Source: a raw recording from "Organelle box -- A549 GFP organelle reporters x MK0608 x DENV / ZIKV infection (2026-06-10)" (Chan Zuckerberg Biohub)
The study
Live human A549 lung adenocarcinoma cells carry a GFP organelle marker and an mCherry virus reporter. Wells combine dengue virus, Zika virus or no infection with MK-0608, described as an inhibitor of viral genome replication, or its solvent DMSO.

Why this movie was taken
It is one of 16 fields of the dengue plus 30 µM MK-0608 condition; dengue plus DMSO and uninfected wells with either treatment were filmed for comparison. Top left, GFP-SEC61B (endoplasmic reticulum); top right, label-free phase, one plane; bottom left, mCherry pAL40, a dengue infection sensor; bottom right, merge, GFP green and mCherry magenta. From general knowledge, not the record, such sensors are anchored in the endoplasmic reticulum and move to the nucleus when the viral protease cuts them. Spinning-disk confocal, 0.352 µm per pixel. Only four frames, 0, 6, 12 and 18 h after the first; filming began a few hours after virus was added, dose not given. Cells can move, divide or detach unseen between frames. GFP is a maximum projection that may not span the full cell depth; gamma is 0.7, bright parts can saturate, and bleaching, drift and focus are uncorrected. Fields of one well may overlap and are not independent replicates.

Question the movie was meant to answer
With dengue virus and MK-0608 present, what happens over 18 h, if anything, to the sensor's location and brightness, the SEC61B pattern and the cells?

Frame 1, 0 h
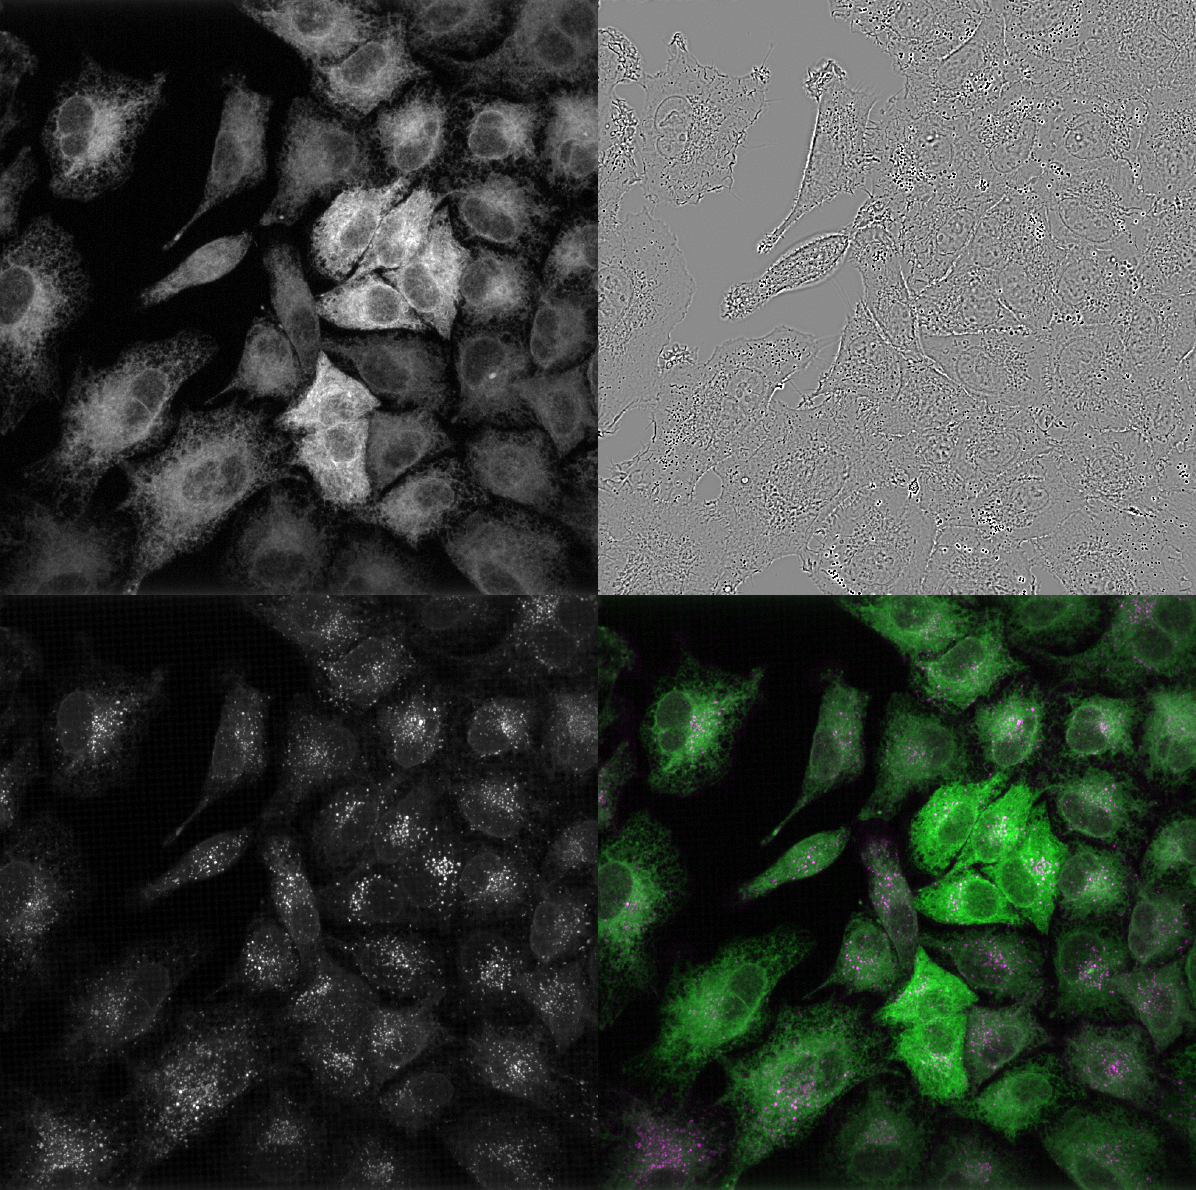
These A549 cells are a potential dengue host whose endoplasmic reticulum (ER) is the organelle the virus needs. In other work, the incoming RNA genome is translated at the ER into a polyprotein, cut partly by the viral protease NS2B-NS3, and copied by NS5 in pockets of remodelled ER membrane. MK-0608, a nucleoside analogue, should block the copying, leaving little template for making protease. The sensor tests this: if it is ER-anchored, as is usual, cleavage should send mCherry into nuclei.

At this first time point no nucleus is clearly filled with mCherry; nuclei are only about as bright as the haze around them, so there is no sign of substantial cleavage. Dengue-infected cells in DMSO and uninfected cells start without filled nuclei too, so this cannot show which cells took up virus. The sensor gives a faint cytoplasmic haze plus bright puncta, often clustered beside the nucleus. The puncta are probably lysosomes or autophagic bodies holding acid-resistant mCherry, though sensor aggregates are possible.

SEC61B outlines nuclear envelopes, some already lobed, and a lacy peripheral ER, without obvious collapse. Its level varies widely between cells; the brightest neighbours may be sisters inheriting high expression. The cells are mostly flat and spread in an epithelial sheet, with elongated cells bordering a cell-free gap.

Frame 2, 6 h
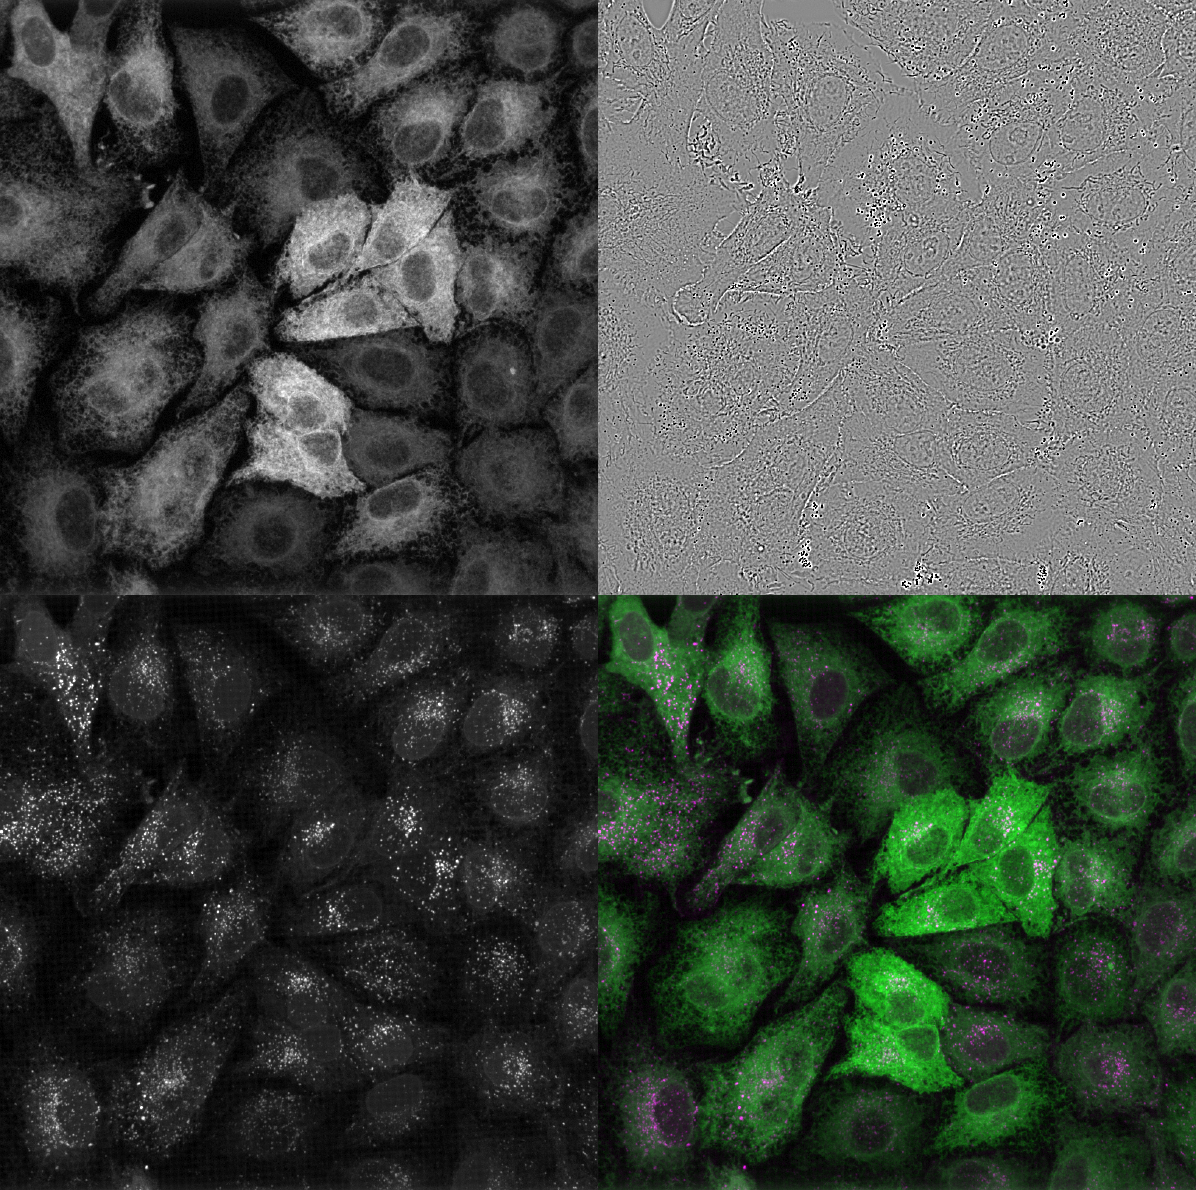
The cells are closing the gap in the sheet, while the sensor gives at most a weak hint of cleavage. Flat cells now cover about four fifths of the formerly open area, probably by crawling and spreading. With six unseen hours, I cannot match every newcomer or exclude divisions. The four SEC61B-bright neighbours and the nearby bright pair persist with the same cell numbers, so contacts and expression differences are stable.

Several nuclei carry faint, diffuse mCherry, level with or slightly above the cytoplasmic haze, but only one, in an elongated cell at the field's edge, is smooth and bright enough to count as filled. In two dengue fields with DMSO, 12 and 16 nuclei are already filled at this time, and uninfected fields have none. Infected cells therefore can cleave the sensor by now, and those with MK-0608 lag behind, as expected if protease made after genome copying normally drives early cleavage. In another ER-anchored reporter, translocation began about 8 h after dengue infection (PMC9640912). Most mCherry contrast is still perinuclear or scattered puncta. SEC61B still marks nuclear rims and a peripheral network, without obvious ER collapse or widespread rounding.

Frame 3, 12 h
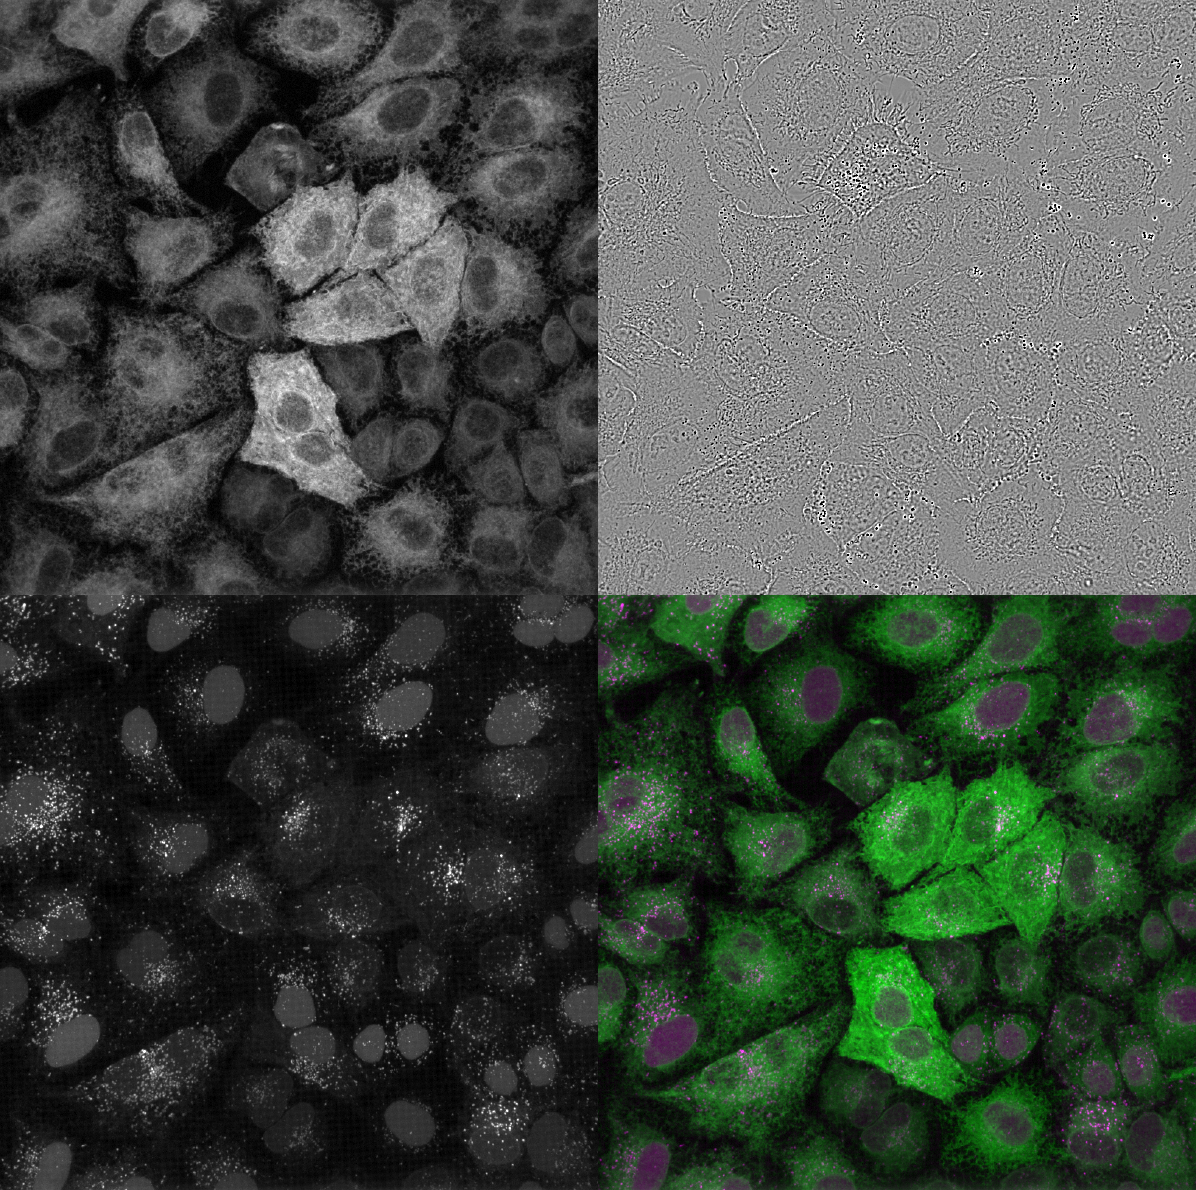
Many cells have now released the sensor into their nuclei, the expected result of viral protease cleavage. mCherry fills about 25 nuclei smoothly, well above the cytoplasm, while puncta remain beside them. Uninfected cells, with or without MK-0608, show no such filling, so drug effects or spontaneous leakage are unlikely causes. Protease from translated incoming genomes or incomplete drug block could explain it. The response is still weaker than in the two DMSO dengue fields, where 38 and 45 nuclei are filled and many cells have packed SEC61B into dense bodies beside the nucleus; almost none do here. MK-0608 therefore seems to delay infection rather than stop it. The SEC61B-bright pair has converted, with nuclei at least three times brighter than the haze, but its four bright neighbours show little nuclear signal, so the response differs between cells.

The cells also still divide: small adjacent pairs replace single cells, including beside the bright pair. Daughters appear matched in sensor state, probably because they inherit their mother's.

One cell above the bright four has contracted, with retraction fibres, no nuclear rim and SEC61B gathered on either side of a dark central band. It is probably in mitosis; similar cells occur in uninfected wells. Elsewhere, sensor-positive cells keep nuclear rims and reticular ER, without obvious collapse.

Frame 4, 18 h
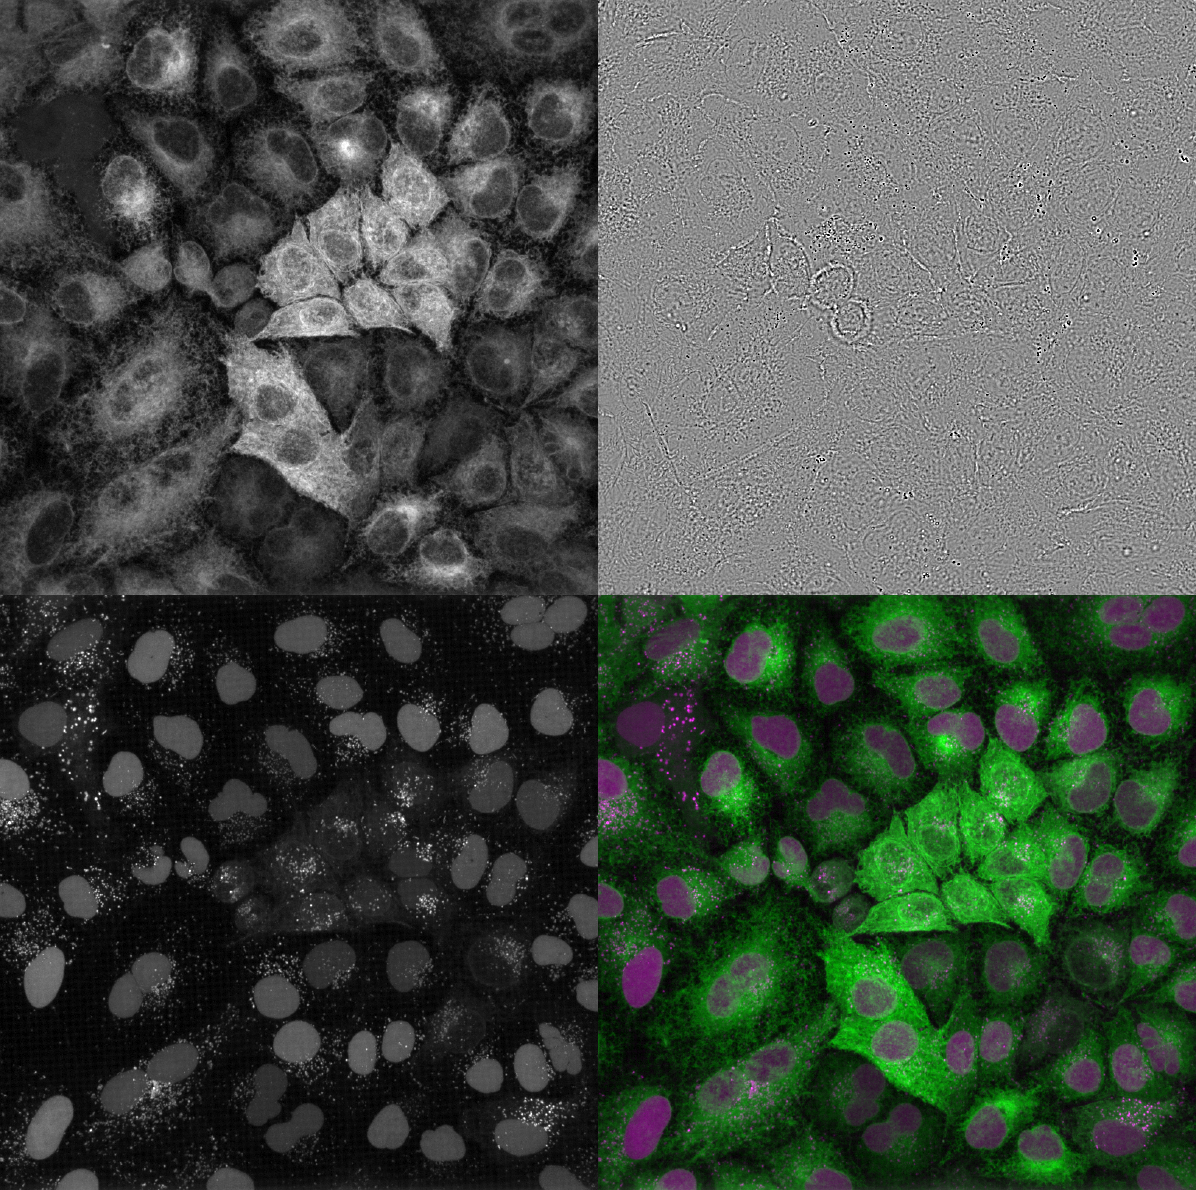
Most cells have now sent the sensor to the nucleus, and a few are gathering their ER into dense bodies. Smooth mCherry fills most nuclei outside the SEC61B-bright group, above a cytoplasm less than half as bright as at 0 h, so the response has spread and strengthened. Filled nuclei are now almost as numerous as in the DMSO dengue fields, though somewhat dimmer.

About six cells hold dense SEC61B beside the nucleus, some in the hollow of a kidney-shaped one. About 25 cells do so in each DMSO field, but almost none in uninfected fields, so the dense ER goes with infection and is much rarer with MK-0608. In other work, flaviviruses concentrate ER into perinuclear replication compartments (PMC10754076), so some replication escaping the drug is plausible. Lobed nuclei are not specific: they occur in uninfected wells and were here at 0 h.

The four bright cells have become about eight, probably one division each, and none has the strong mCherry fill. Two adjacent ones, perhaps sisters, carry a faint smooth fill about 1.5 times the haze, so conversion may be starting there. The others are perhaps uninfected, or infected too weakly to cleave the sensor.

Two rounded, unconverted neighbours beside them are probably daughters of the unconverted cell there at 12 h, and two small cells next to those share filled, crescent-shaped nuclei. The contracted 12 h cell cannot be traced with certainty. Widespread cell loss is not evident.

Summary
Dengue RNA is translated at the ER, and the viral protease can cut an ER-anchored sensor so that mCherry enters nuclei. MK-0608 should block genome copying, and so limit protease. At 0 h the cells held mCherry as cytoplasmic haze and puncta, with no clearly filled nuclei. By 6 h they had largely closed the sheet's gap, and one nucleus was clearly filled, against 12 and 16 in two dengue fields with DMSO. By 12 h about 25 nuclei were smoothly filled, one cell was probably in mitosis, and small, matched cell pairs suggested recent division. By 18 h most nuclei outside one SEC61B-bright group were filled over darker cytoplasm, as expected if sensor moves from ER to nucleus. That group grew from four cells to about eight between 12 and 18 h, retaining haze and puncta without strong nuclear fill. About six sensor-positive cells held dense SEC61B beside the nucleus. The sheet remained populated, with a few contracted or rounded cells and no obvious widespread loss.

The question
The movie and its controls answer much of it. mCherry relocates to most nuclei between 6 and 18 h. Nuclear signal rises and haze more than halves, while mean mCherry over cell-covered area changes by less than 10%, so the sensor mainly moves rather than brightens. Uninfected fields with DMSO or MK-0608 show no such filling, so infection, most simply viral protease, is the likely cause, not drug or leakage. Compared with DMSO dengue fields, filling lags by roughly one 6 h frame (1, 25 and 48 filled nuclei at 6, 12 and 18 h, against 12–16, 38–45 and 43–49) and ends somewhat dimmer; a second drug-treated field behaves alike. SEC61B stays reticular in most cells, and dense juxtanuclear ER is much rarer than with DMSO. MK-0608 thus appears to delay and weaken infection without stopping it. Reported half-maximal doses of this compound (7-deaza-2'-C-methyladenosine) against several flaviviruses are 5–15 µM (PMC4862633), so incomplete block at 30 µM is plausible, but translation of incoming genomes could also contribute. Cells spread, some divide, and most persist. A few fields from one well per condition cannot give potency, and replication itself is not measured.

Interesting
1. The four SEC61B-bright cells and their probable daughters stay without strong fill while the equally bright pair converts. High SEC61B alone therefore probably does not protect; a related group may have escaped infection, resisted it or carry poorly cleavable sensor. Two adjacent daughters are faintly filled at 18 h, so some may be late rather than resistant. The contrast is clear, its cause unknown. Stain for NS3 and dsRNA, and reinfect isolated clones.

2. Dense SEC61B beside nuclei appears in a few cells at 18 h, after the sensor has moved. With DMSO it is common by 12 h; uninfected cells almost lack it. MK-0608 may thus hold back ER reorganisation more than sensor cleavage, perhaps because little protease suffices to cut the sensor. I am fairly sure of the difference in these fields, unsure of its cause. Lobed nuclei, also found without virus, are not evidence of it. Use dsRNA staining and electron microscopy in timed samples.

3. The converted bright pair remains two cells through 18 h, while the weakly responding four roughly double. Infection might slow the cell cycle, but this is one pair, and small positive pairs elsewhere could be daughters of infected cells. My confidence is low. Film every 10–15 minutes with a cell-cycle reporter, timing divisions against conversion in all conditions.

